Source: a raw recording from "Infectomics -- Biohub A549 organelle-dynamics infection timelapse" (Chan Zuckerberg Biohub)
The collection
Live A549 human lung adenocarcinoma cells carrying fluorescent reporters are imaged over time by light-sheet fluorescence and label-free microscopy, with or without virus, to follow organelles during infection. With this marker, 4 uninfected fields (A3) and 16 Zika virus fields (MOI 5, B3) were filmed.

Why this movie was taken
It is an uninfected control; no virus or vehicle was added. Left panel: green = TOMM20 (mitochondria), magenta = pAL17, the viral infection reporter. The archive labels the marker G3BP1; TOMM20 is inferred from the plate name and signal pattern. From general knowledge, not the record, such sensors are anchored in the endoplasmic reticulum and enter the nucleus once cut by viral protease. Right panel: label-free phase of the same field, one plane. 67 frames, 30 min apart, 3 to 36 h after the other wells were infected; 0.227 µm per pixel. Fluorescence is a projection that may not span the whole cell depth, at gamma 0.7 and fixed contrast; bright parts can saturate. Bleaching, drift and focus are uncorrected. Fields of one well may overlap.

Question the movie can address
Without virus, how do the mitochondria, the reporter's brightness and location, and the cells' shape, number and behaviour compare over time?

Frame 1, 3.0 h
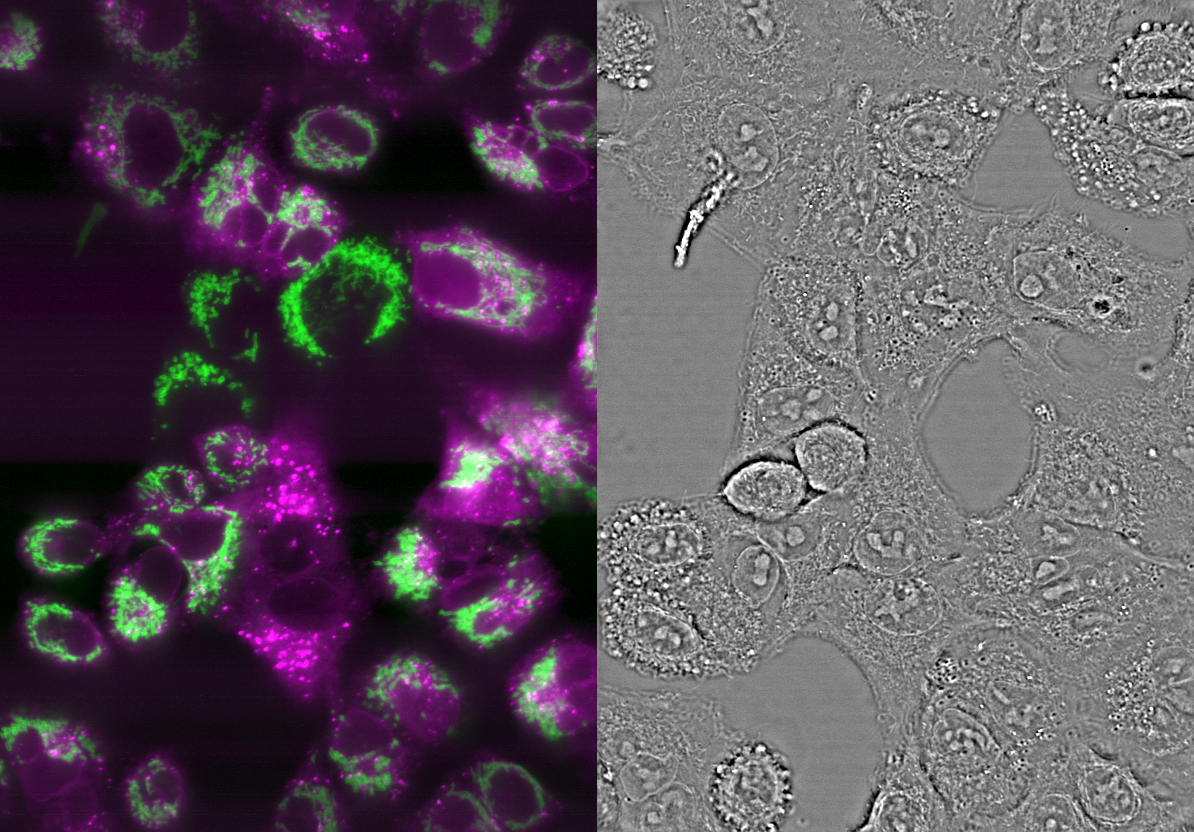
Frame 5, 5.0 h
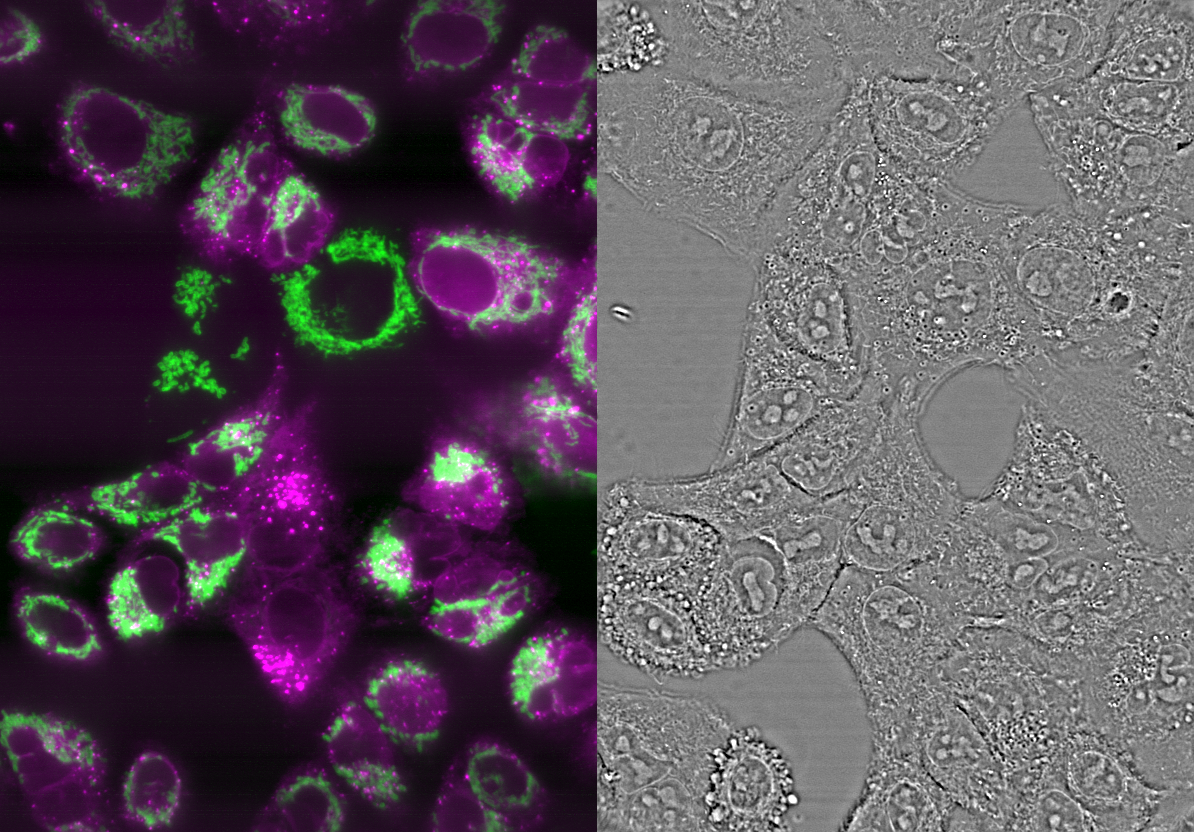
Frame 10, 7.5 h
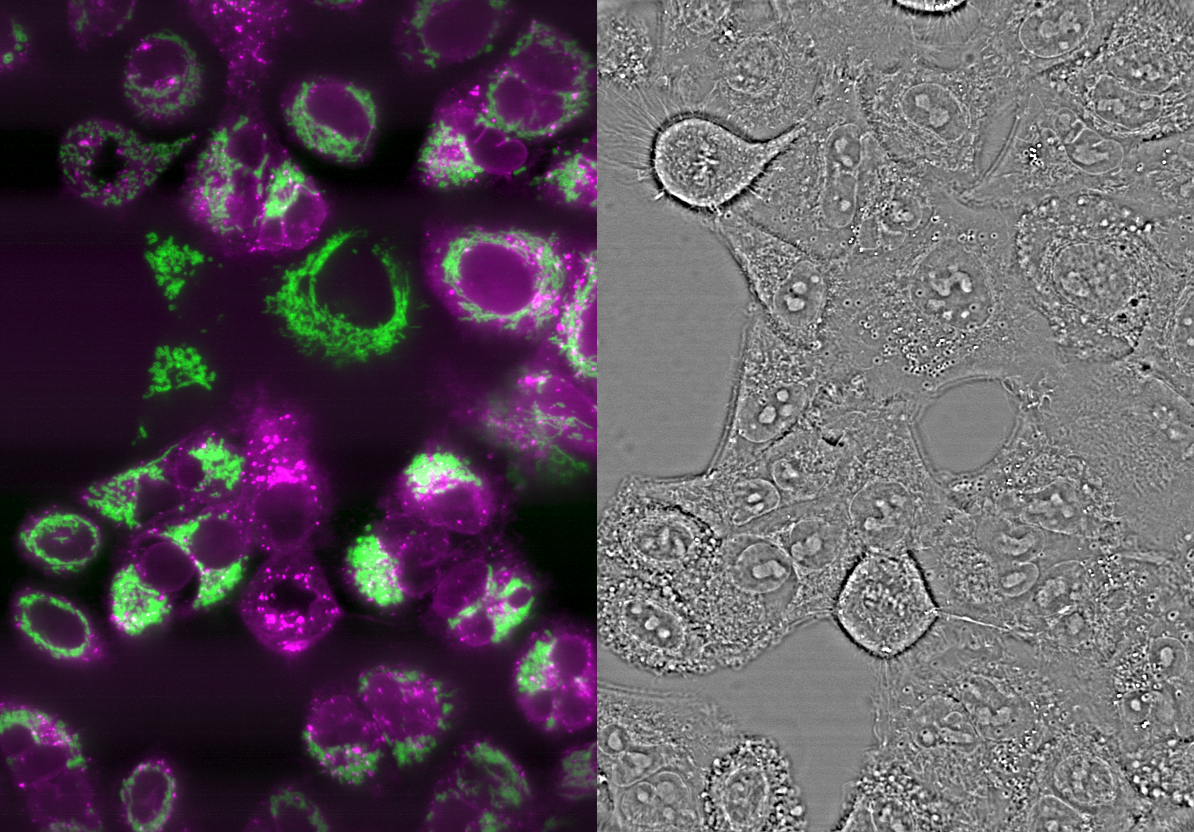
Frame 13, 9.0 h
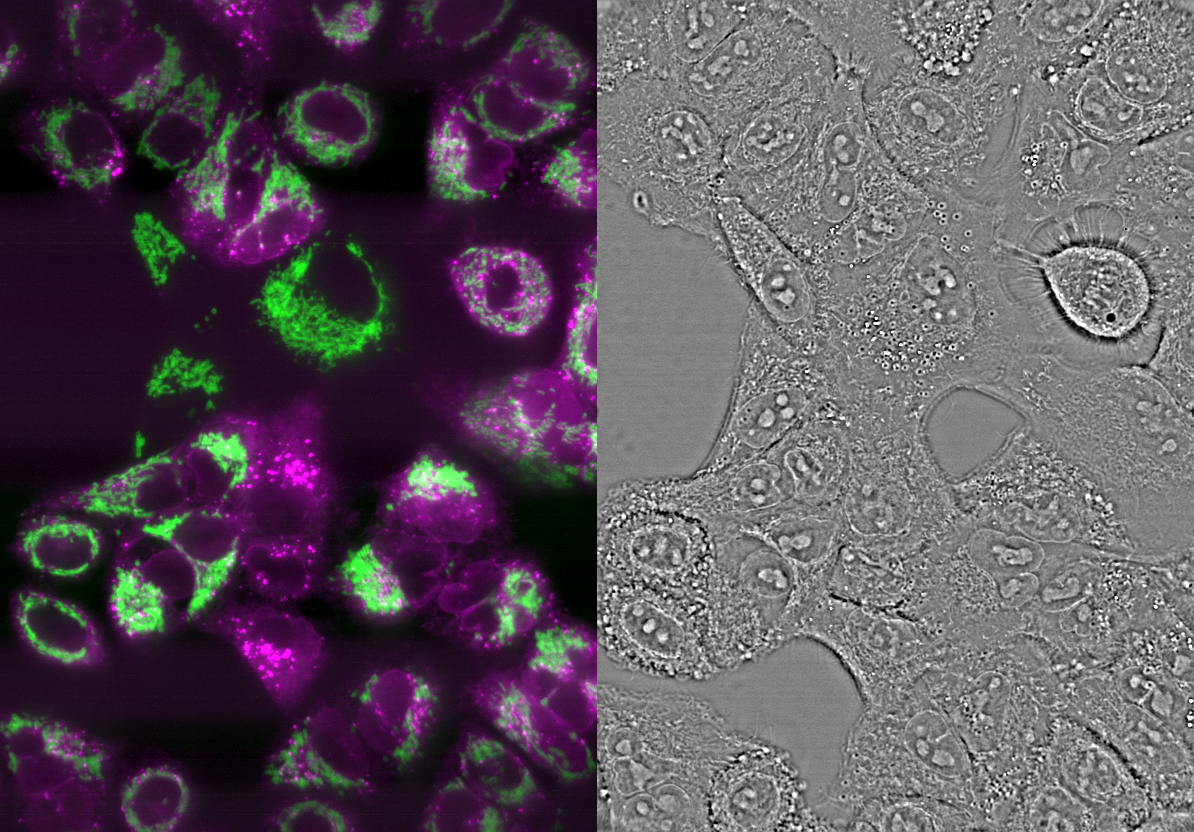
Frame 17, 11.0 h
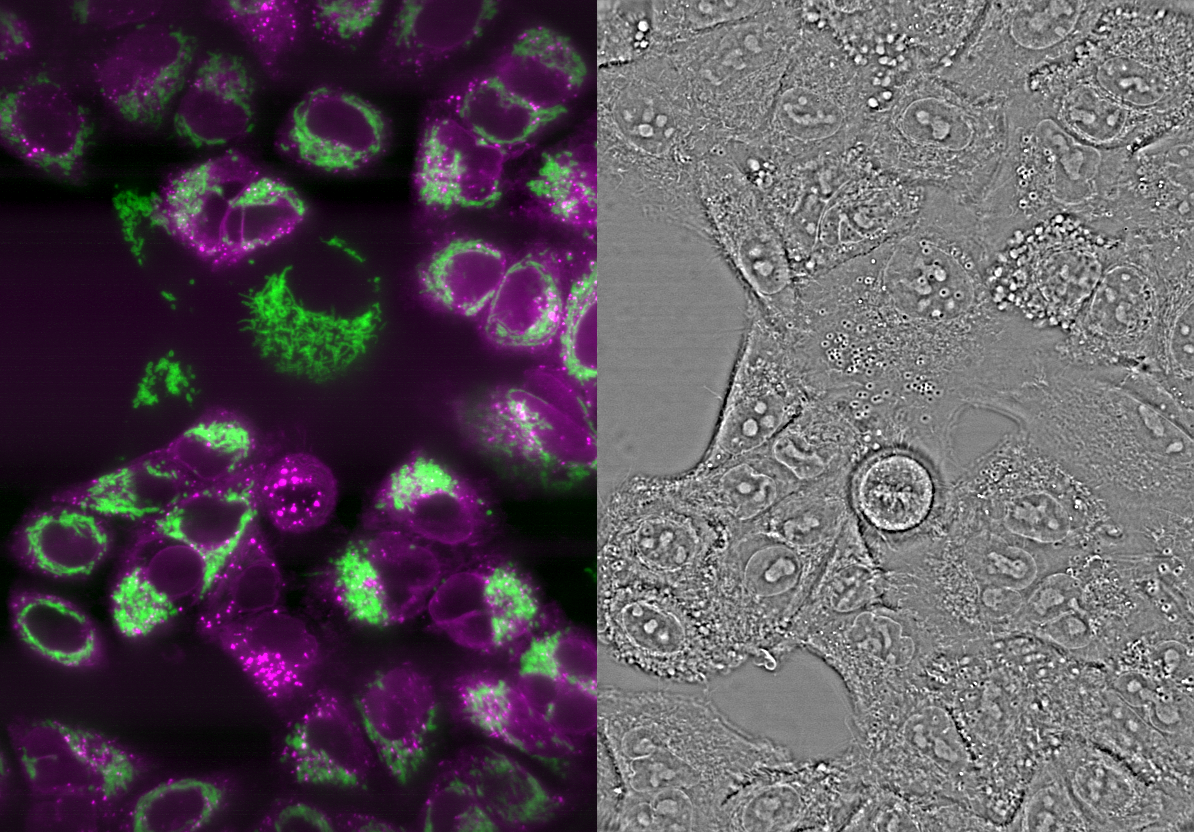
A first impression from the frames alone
Sensor fills a nucleus without virus, returns after mitosis and later fades. Seen: the mother's nucleus is evenly filled and sharply bounded at 3-8.5 h, its mitotic centre is dark at 9 h, both daughter nuclei are filled by 10 h, and they fade after about 28 h. At 5-8.5 h few mitochondria overlie the mother's nucleus, so organelles stacked above it look a weak explanation, though ER is not marked separately. Inference: a minor soluble sensor pool, from leaky cutting by a host protease or a truncated or mis-targeted product, enters the nucleus and is re-imported after division. A heritable expression state or integration variant would explain the persistence through division. This is a possible source of false positives in the infected wells.

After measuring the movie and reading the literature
Bright sensor cell; daughters' nuclei stay relatively bright
In an uninfected culture one bright cell shows virus-sensor signal over its nucleus in an ordinary proportion; after it divides the daughters' nuclei sit in the upper tail of uninfected cells for hours and then dim, partly because the image background shifted.

What cannot be tested comes first: there is no ER or nuclear marker, no optical section and no biochemistry, so this movie cannot say why sensor signal lies over these nuclei.

What is seen is one lineage. A bright uninfected cell has a smooth, mitochondria-free nucleus with sensor signal at 3-8.5 h, divides at 9 h, and both daughter nuclei carry signal by 10-10.5 h. In the sensor channel alone the mother's nucleus is darker than her cytoplasm. Her nuclear-to-cytoplasmic ratio is 0.62-0.70, and 19 of 46 other uninfected nuclei exceed hers at the first frame. By a second measure she is 11th of 47. So she is bright rather than mislocalised. True translocation looks very different: 14 of 15 late infected nuclei exceed 1, with a median of 4.55.

The daughters go against a wholly ordinary reading. At 18.5-22.5 h their ratios are matched by only 1-7 of 55 uninfected nuclei in one measure and 5-12 of 55 in the other, and their absolute nuclear signal by 0-2 of 55. The left daughter reaches 1.16 while its cytoplasm dims. A lasting soluble pool would do this; so would thicker, rounder daughters with more ER above the nucleus, since this is a projection. I cannot separate them.

Mitosis gives a weak hint. The chromosome area is three-fold darker than the nucleus thirty minutes earlier, and two other divisions go the same way. Overlying ER alone would hardly do that, but the spindle pushes membrane aside and the cell rounds up. This is suggestive only. Leaky host-protease cutting, truncation and a heritable integration state remain untested.

The fade after 28 h is partly made by the image. At 28.5 h a reporter-negative cell on the same rows steps down together with the left nucleus, and the right nucleus follows at 29 h. The nuclei fall further than the visible step, and their ratios return to mid-range (20-22 of 55 as high), but background has clipped at zero, so any real loss cannot be sized. Median nuclear signal falls two- to 3.6-fold in all four uninfected fields anyway.

Nearest known is the FlavER dengue reporter, whose authors correct for non-specific nuclear fluorescence; a coronavirus sensor paper attributes resting nuclear background to out-of-focus light. What is left as new is only a single lineage with moderately raised daughter ratios. On false positives: raw nuclear brightness could mislead, but no nucleus of this lineage comes near the infected median.

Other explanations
1. Lineage-specific soluble product, by leak cutting or truncation (about 15%). For: daughters in the upper tail, N-B higher than 53-55 of 55 nuclei at 18.5-22.5 h, signal returns after mitosis. Against: mother's ratio ordinary; no accumulation above cytoplasm comparable to infection; no test of fragments.
2. Overlying ER or out-of-focus light alone, strongest in thick, rounded daughters (about 15%). For: projection image, N tracks C. Against: chromosome area darker than the nucleus.
3. Heritable expression state or integration variant (a few per cent). One lineage; inherited protein alone would also give bright daughters.
4. Active nuclear loss after 28 h: cannot be told from the black-level step, although ratios do fall.
5. Stray infection: against, ratios decline rather than rise.

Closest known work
Nearest: PMC9640912 (passages opened), FlavER dengue reporter; corrects for non-specific nuclear fluorescence from the widefield microscope by dividing by ER signal in the same nuclear region. Differs: U2OS, dengue, ER marker present. 
PMC11203561 (passages opened): ER-to-nucleus SARS-CoV-2 sensor; out-of-focus light raises resting nuclear background. Different virus.
PMC5850402 (passages opened): Zika reporter in A549; no translocation in mock movies, nuclear:total ratio scored. Construct may differ.
PMC5697845 (passages opened): dengue Cre sensor with a non-infected background fraction. Different readout.
Left as new: following resting nuclear signal through one division, with daughters in the upper tail; not described in the passages read.

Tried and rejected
Rejected: the mother as an outlier (19 of 46 others higher in r1). NOT rejected: daughters as upper-tail cells (1-12 of 55 as high at frames 32-40, both measures). My first draft called the whole lineage ordinary; a check narrowed that to the mother. Fade as pure biology: rejected, since a reporter-negative neighbour steps down too. Fade as pure artefact: also not shown, the nuclei drop more than the visible offset.
Could processing have made it? Projection can put ER light over a nucleus; row-banded black level certainly altered the fade; cytoplasm rings include neighbours or background (the uninfected r1 values above 1 are partly this). Comparison nuclei come from frames 34/40, not each lineage frame, and fields may overlap.

